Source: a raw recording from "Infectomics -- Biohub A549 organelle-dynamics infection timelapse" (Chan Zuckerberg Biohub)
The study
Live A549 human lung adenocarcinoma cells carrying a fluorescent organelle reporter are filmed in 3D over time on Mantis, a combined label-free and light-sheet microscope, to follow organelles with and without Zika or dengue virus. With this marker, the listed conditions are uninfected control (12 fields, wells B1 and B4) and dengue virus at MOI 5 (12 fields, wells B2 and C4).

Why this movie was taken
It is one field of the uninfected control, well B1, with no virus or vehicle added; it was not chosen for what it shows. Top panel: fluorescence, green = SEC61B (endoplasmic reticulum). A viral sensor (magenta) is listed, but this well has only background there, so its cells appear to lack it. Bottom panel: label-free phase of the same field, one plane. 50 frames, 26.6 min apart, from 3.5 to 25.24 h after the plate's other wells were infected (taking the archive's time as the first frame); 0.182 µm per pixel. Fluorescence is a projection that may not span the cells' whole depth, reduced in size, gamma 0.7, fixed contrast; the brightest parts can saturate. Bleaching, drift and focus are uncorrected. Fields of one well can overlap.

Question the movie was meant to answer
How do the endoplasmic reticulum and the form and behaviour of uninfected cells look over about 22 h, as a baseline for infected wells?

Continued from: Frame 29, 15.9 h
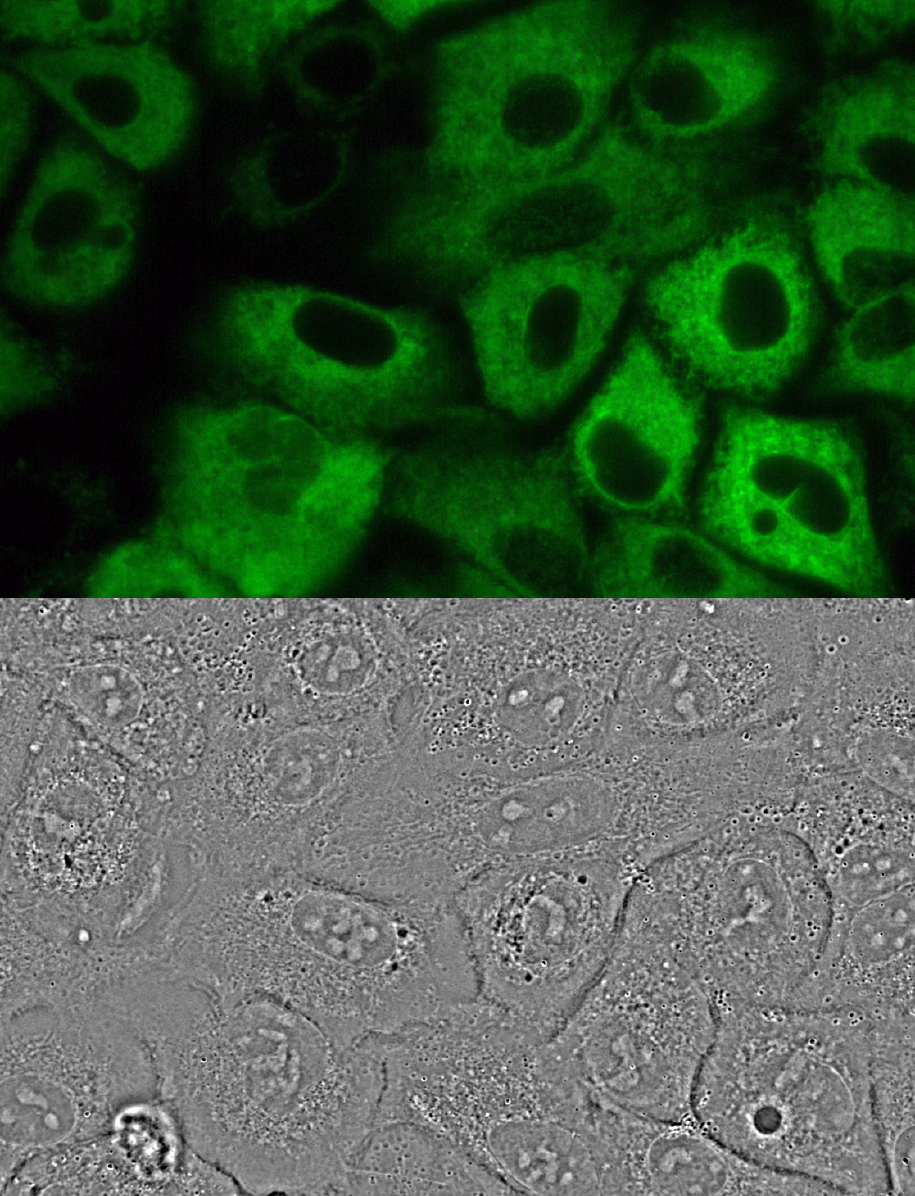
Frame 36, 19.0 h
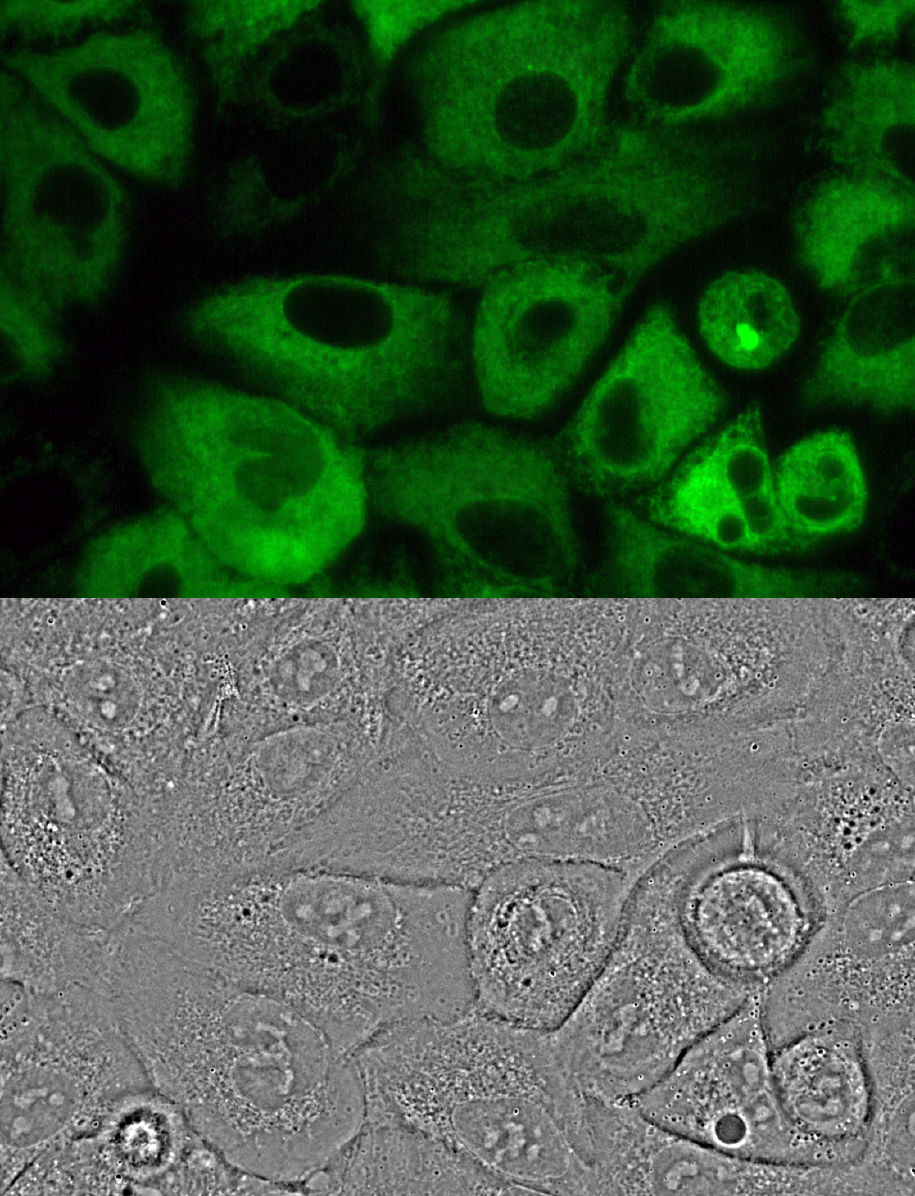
Two strongly SEC61B-expressing cells enter mitosis, showing that marked nuclear lobing does not prevent division here. The cell with the folded nucleus and ER-ringed sphere was still spread at 16.4 h. By 16.8 h it had rounded and lost its nuclear outline, its ER forming curved strands around a dark central zone, probably chromosomes and spindle. By 17.2 h there are two daughters, each with an elongated SEC61B-poor zone, and they flatten from 17.7 h.

The sphere, 4.9 µm across before division, cannot be identified at 16.8-17.2 h. It returns in only one daughter, 3 µm across in phase at 17.7 h and about 5 µm by 19.0 h. It may have been carried out of the imaged plane and inherited whole, or have shrunk and re-formed. Both daughters again have irregular nuclei: one has two compartments besides the sphere, the other a crescent. Uneven nuclear reassembly or chromosome missegregation could explain this, but one plane cannot exclude connected lobes.

The neighbour's smooth nucleus indents sharply at 18.6 h, then the cell rounds by 19.0 h, leaving a retraction fibre. As at 3.9 h, the indentation precedes rounding, and may reflect dynein pulling on the envelope at prophase. An intense SEC61B patch, over three times the cell's median, probably marks clustered ER membranes, perhaps near a spindle pole, where ER gathers in other dividing animal cells [PMC6713755].

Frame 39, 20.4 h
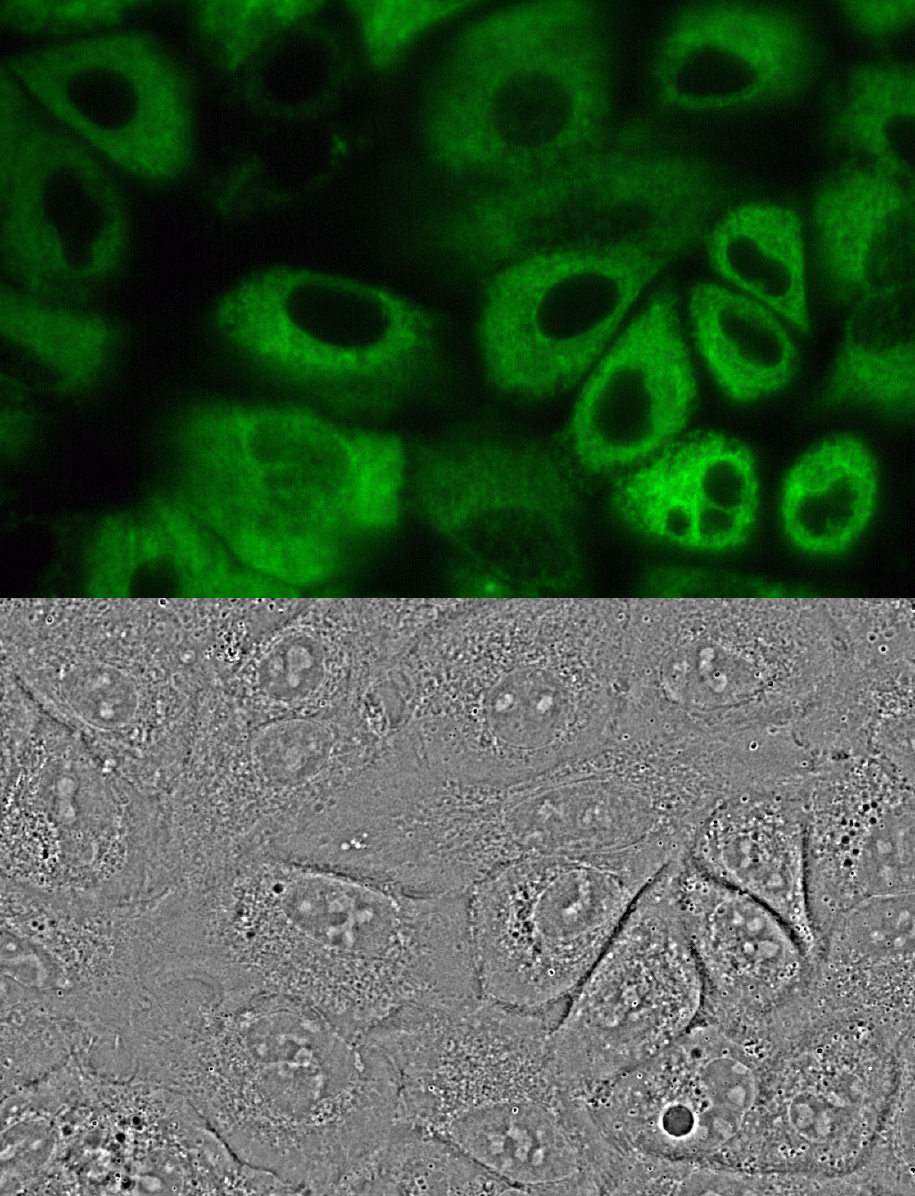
The rounded neighbour completes division, giving this control another full mitosis. By 19.5 h it has split into two smooth, closely apposed daughters. By 19.9 h SEC61B-bearing ER encloses an elongated, indented nucleus in each, lying roughly parallel to the division plane. At 20.4 h both daughters are more angular and show nucleoli, suggesting that nuclear import and transcription have resumed. The intense SEC61B patch is absent from both daughters by 19.5 h. This fits a transient cluster of mitotic ER that dispersed or was reabsorbed into the network, rather than a lasting aggregate.

The earlier division's daughters keep spreading. The sphere stays in one, whose two other compartments remain separated by a thin SEC61B line at every time point. This makes transient reassembly less likely and points to a stable deep fold or separate nuclei. The sister's crescent has opened into a broader, lobed nucleus, so its shape is still relaxing.

The compacted granular body shrinks from 19.0 to 19.9 h and is gone at 20.4 h, leaving scattered dark granules among the cells there. It was probably engulfed and broken down; airway epithelial cells can ingest apoptotic cells [PMC7448217]. No channel here reports death or uptake, so the body's origin and fate stay open.

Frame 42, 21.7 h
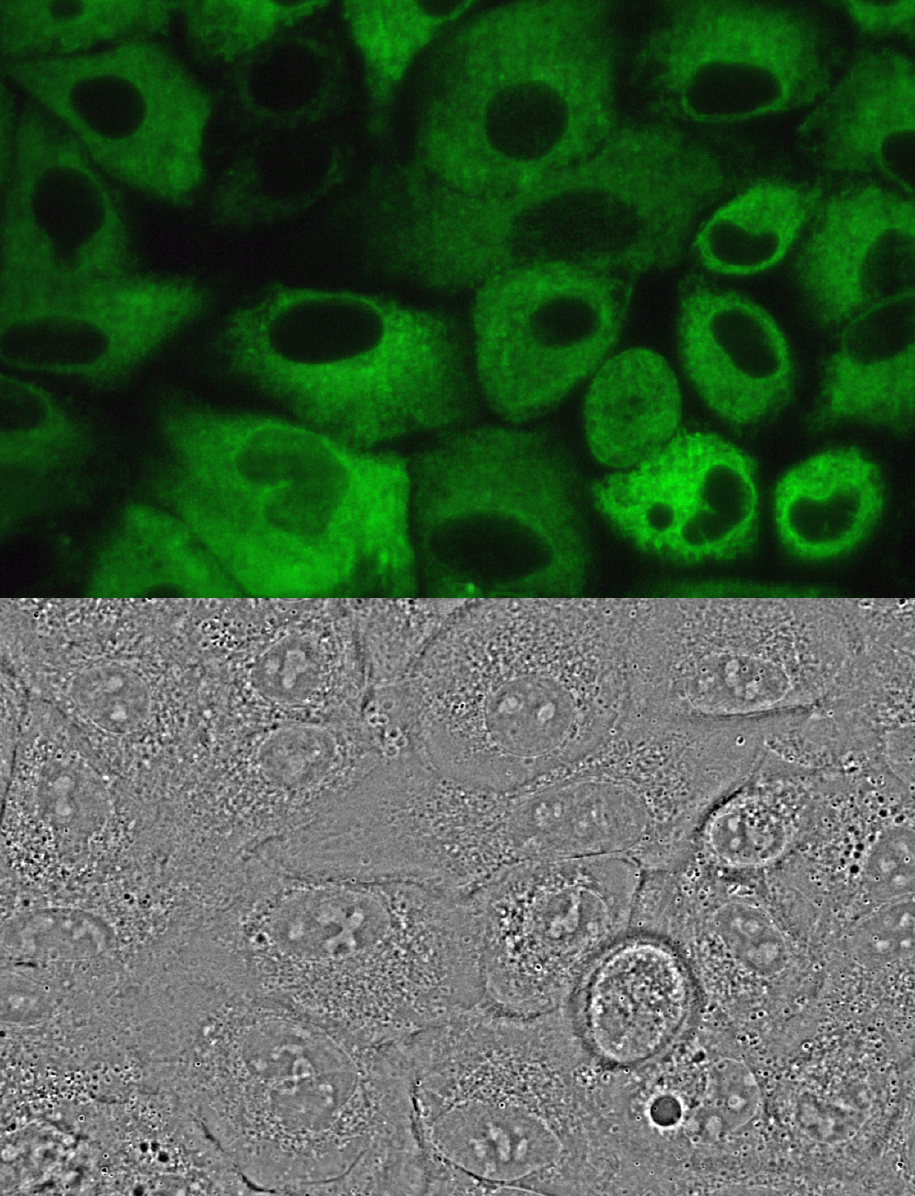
The strongly SEC61B-expressing cell whose lobed nucleus reshaped through the first half of the movie rounds up between the two recently divided pairs, possibly entering mitosis. It is still tapered at 21.2 h, though its nuclear void has shrunk and blurred and its nucleoli are indistinct; by 21.7 h it is a phase-bright ball with SEC61B almost throughout. Several earlier dividing cells showed a dark chromosome zone, so its absence leaves another possibility: the cell contracted and grew taller, and its nucleus left the fluorescence plane.

In the daughter carrying the sphere, the partition between compartments thins and then opens, leaving a short SEC61B-positive spur by 21.7 h. One lobed nucleus with a deep envelope fold is therefore likelier than separate nuclei. The sphere persists.

The later division's daughters diverge. One keeps spreading around an oval nucleus; the other rounds again and its nucleus becomes crescent-shaped around dense ER, perhaps pushed by a centrosome–Golgi cluster. Flat cells look brighter, but the background rises at the same time, at 20.8 h, so this cannot be read as more ER.

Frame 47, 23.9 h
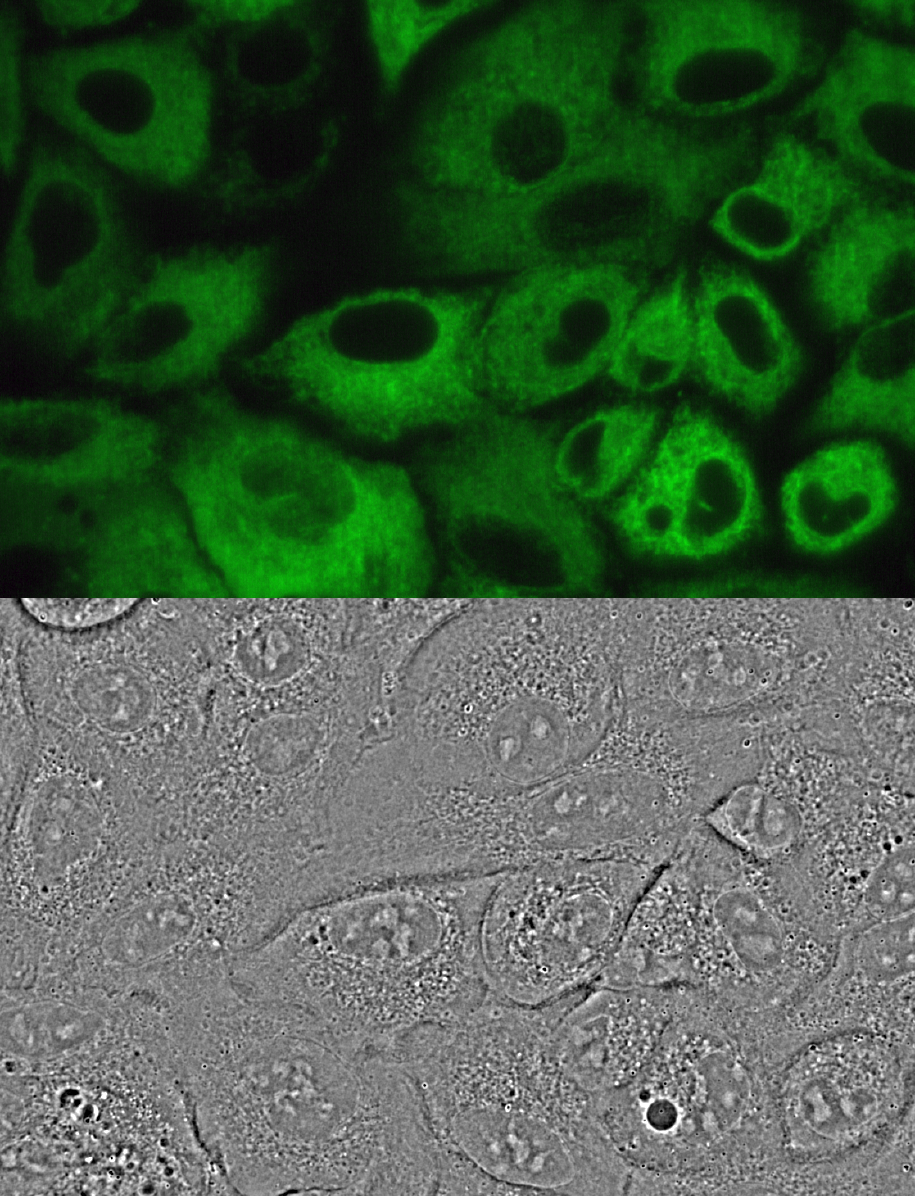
The ball-shaped cell was in mitosis: it has divided and both daughters have returned to interphase form, which settles the earlier doubt in favour of division over simple contraction. By 22.1 h two rounded daughters lie apart, still without a clear nuclear void, so the fluorescence plane probably missed their chromosomes. An SEC61B-lined nucleus appears in one at 22.6 h and in the other by 23.0 h. Both nuclei then enlarge, as expected when a rebuilt envelope resumes import, but stay off-centre, with most ER massed on one side. By 23.9 h the daughters are wedge-shaped and fitted between neighbours, so division fits into the crowded sheet without a visible gap.

Nuclear shapes left by the earlier divisions also relax. The crescent nucleus in the re-rounded daughter fills out into an oval while its ER spreads to one side, though phase shows the cell still contracted. In the sphere-bearing daughter the nucleus becomes a single oval with only a short internal SEC61B line, supporting a resolving envelope fold. The sphere itself persists.

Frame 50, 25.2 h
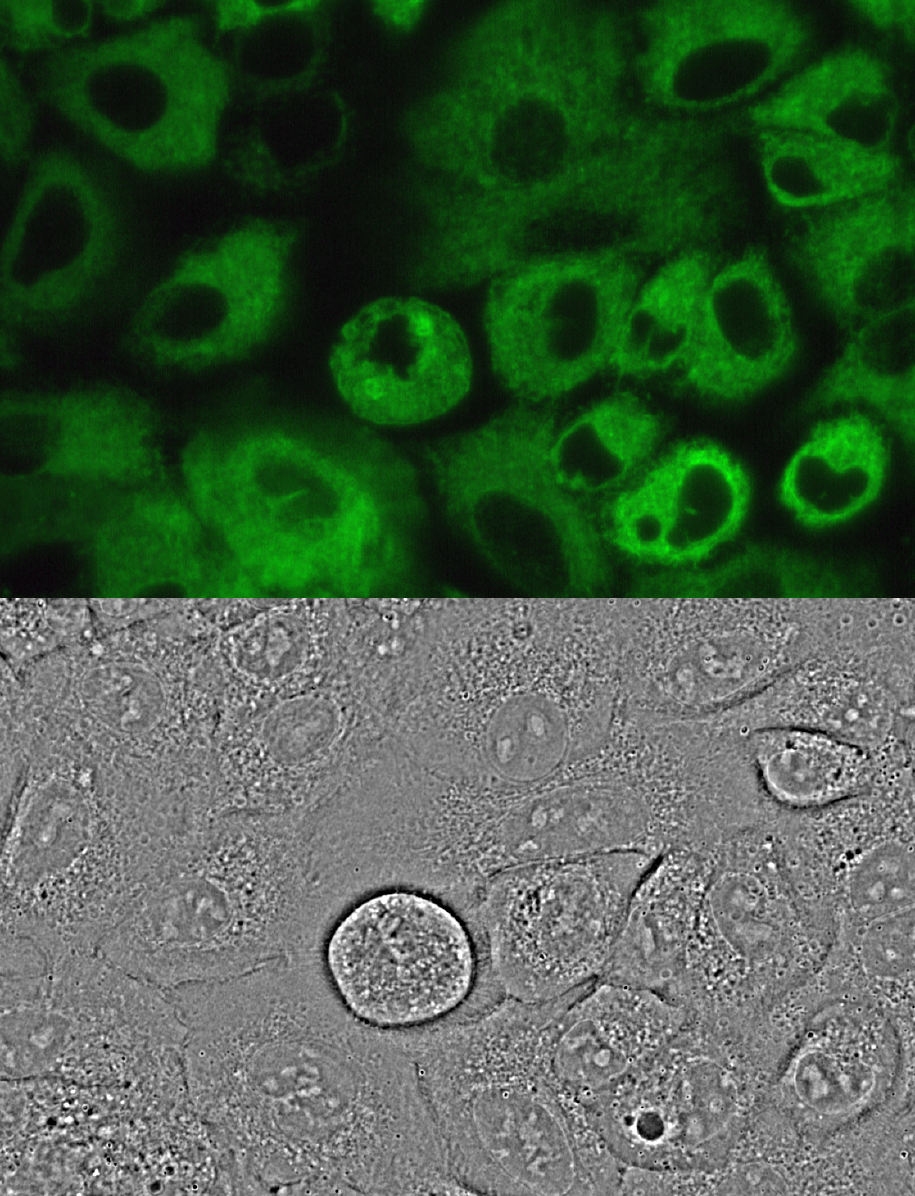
The elongated edge cell, followed since the start, enters mitosis as the movie ends. Its nucleus was smooth at 24.3 h and notched at 24.8 h while the cell was still spread; by 25.2 h the cell is a sphere with a jagged dark zone replacing the nuclear outline. As in earlier divisions, nuclear indentation precedes rounding. This suggests prometaphase: the envelope has probably broken down and its membrane joined the ER, which is kept away from the chromosomes. Intense SEC61B patches border that zone, as in the 19.0 h cell, supporting transient ER clustering during mitosis. At the field's edge, a cell that had rounded by 23.5 h appears as two rounded bodies at 24.3 h, probably another division.

The ball-shaped cell's wedge-shaped daughters keep ER massed on one side. Their nuclei broaden but develop notched outlines, so reassembled nuclei do not simply round up. The sphere and short internal SEC61B line persist in the other daughter, and its sister's nucleus stays indented around dense ER.

Higher in the sheet, the daughter that had re-rounded after the 19.5 h division pulls away, its nucleus moving about 9 µm between 24.3 and 24.8 h. An SEC61B-positive fragment lies behind it at 24.8 h, probably a torn-off tail, and is gone by 25.2 h. Divisions, contraction and irregular nuclei thus all belong to the uninfected baseline.

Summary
These A549 cells form a motile, proliferating epithelial sheet. ER membrane marked by SEC61B is densest around each nucleus, thins toward the lamellae and is continuous with the nuclear envelope. From 3.5 h, cells extended lamellae into bare substrate, and the banks met by 15.9 h. Six divisions were completed: about 4.4-4.8, two at 11.5-11.9 (one cut by the field edge), 16.8-17.2, 19.0-19.5 and 21.7-22.1 h. Another cell was apparently in prometaphase at 25.2 h, and one at the field edge probably divided by 24.3 h. In most divisions the cell rounded and its nuclear outline disappeared. Where the fluorescence plane caught them, SEC61B-bearing membranes surrounded a zone without signal, probably chromosomes and spindle. ER-bounded nuclei returned in the daughters within about an hour, then changed shape for hours. Cells also rounded without dividing: the isolated cell re-spread at 8.4-9.3 h, and the compact cell contracted and relaxed repeatedly, suggesting changes in cortical tension or adhesion. Lobed and folded nuclei were common from the start.

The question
Partly answered. Without virus, interphase ER stays perinuclear and continuous in appearance, while reporter level differs widely between neighbours (3.5, 13.7 and 20.4 h). Normal behaviour includes spreading, gap closure, division, reversible rounding, blebbing, deep nuclear folds, bright ER patches in some mitoses and one ER-ringed inclusion. None of these alone should be read as a dengue effect. A granular mass compacted by 13.7 h and vanished by 20.4 h; it may be a dying cell or debris cleared by neighbours, so cell death is not established. This is one field, with no infected comparison here. Tubules and replication-scale membranes are unresolved. The brightest signal falls by about 40%, mostly in the first 9 h as bleaching would do, and focus shifts and a background step at 20.8 h add to it, so gradual changes in ER amount cannot be read.

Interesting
1. Some deep nuclear folds come and go, while one cell below the free edge kept its fold from the start to at least 23.9 h; two lobed cells divided. The sphere-bearing daughter's partition opened by 21.7 h, and only a short SEC61B line remained at 25.2 h. Uneven envelope reassembly or cytoskeletal pressure could cause this. I am fairly confident of remodelling, not of cause; image lamin and DNA in 3D while inhibiting myosin or microtubules.

2. Mitotic ER formed intense patches beside the chromosome zone in three cells, at 16.8, 19.0 and 25.2 h, reaching 2.5 to nearly 4 times the cell's median; the 19.0 h patch was gone by 19.5 h. Cells at 4.4, 11.5 and 21.7 h showed none in the imaged plane, while a mitotic cell in another uninfected well did. They may be ER clusters near spindle poles, or stacked membranes. Recurrence is clear, identity uncertain; add tubulin and DNA markers, a second ER marker and correlative electron microscopy.

3. The ER-ringed sphere grew from about 2.5 µm at 5.3 h to 4.9 µm at 16.4 h, dropped out of view during division and returned in only one daughter, reaching about 5 µm by 19.0 h. It could be a large lipid droplet or vacuole, inherited whole or re-formed. Unequal distribution is well supported, identity and continuity are not; test with neutral-lipid and lysosomal dyes in 3D through division, then track daughters' cell-cycle lengths.

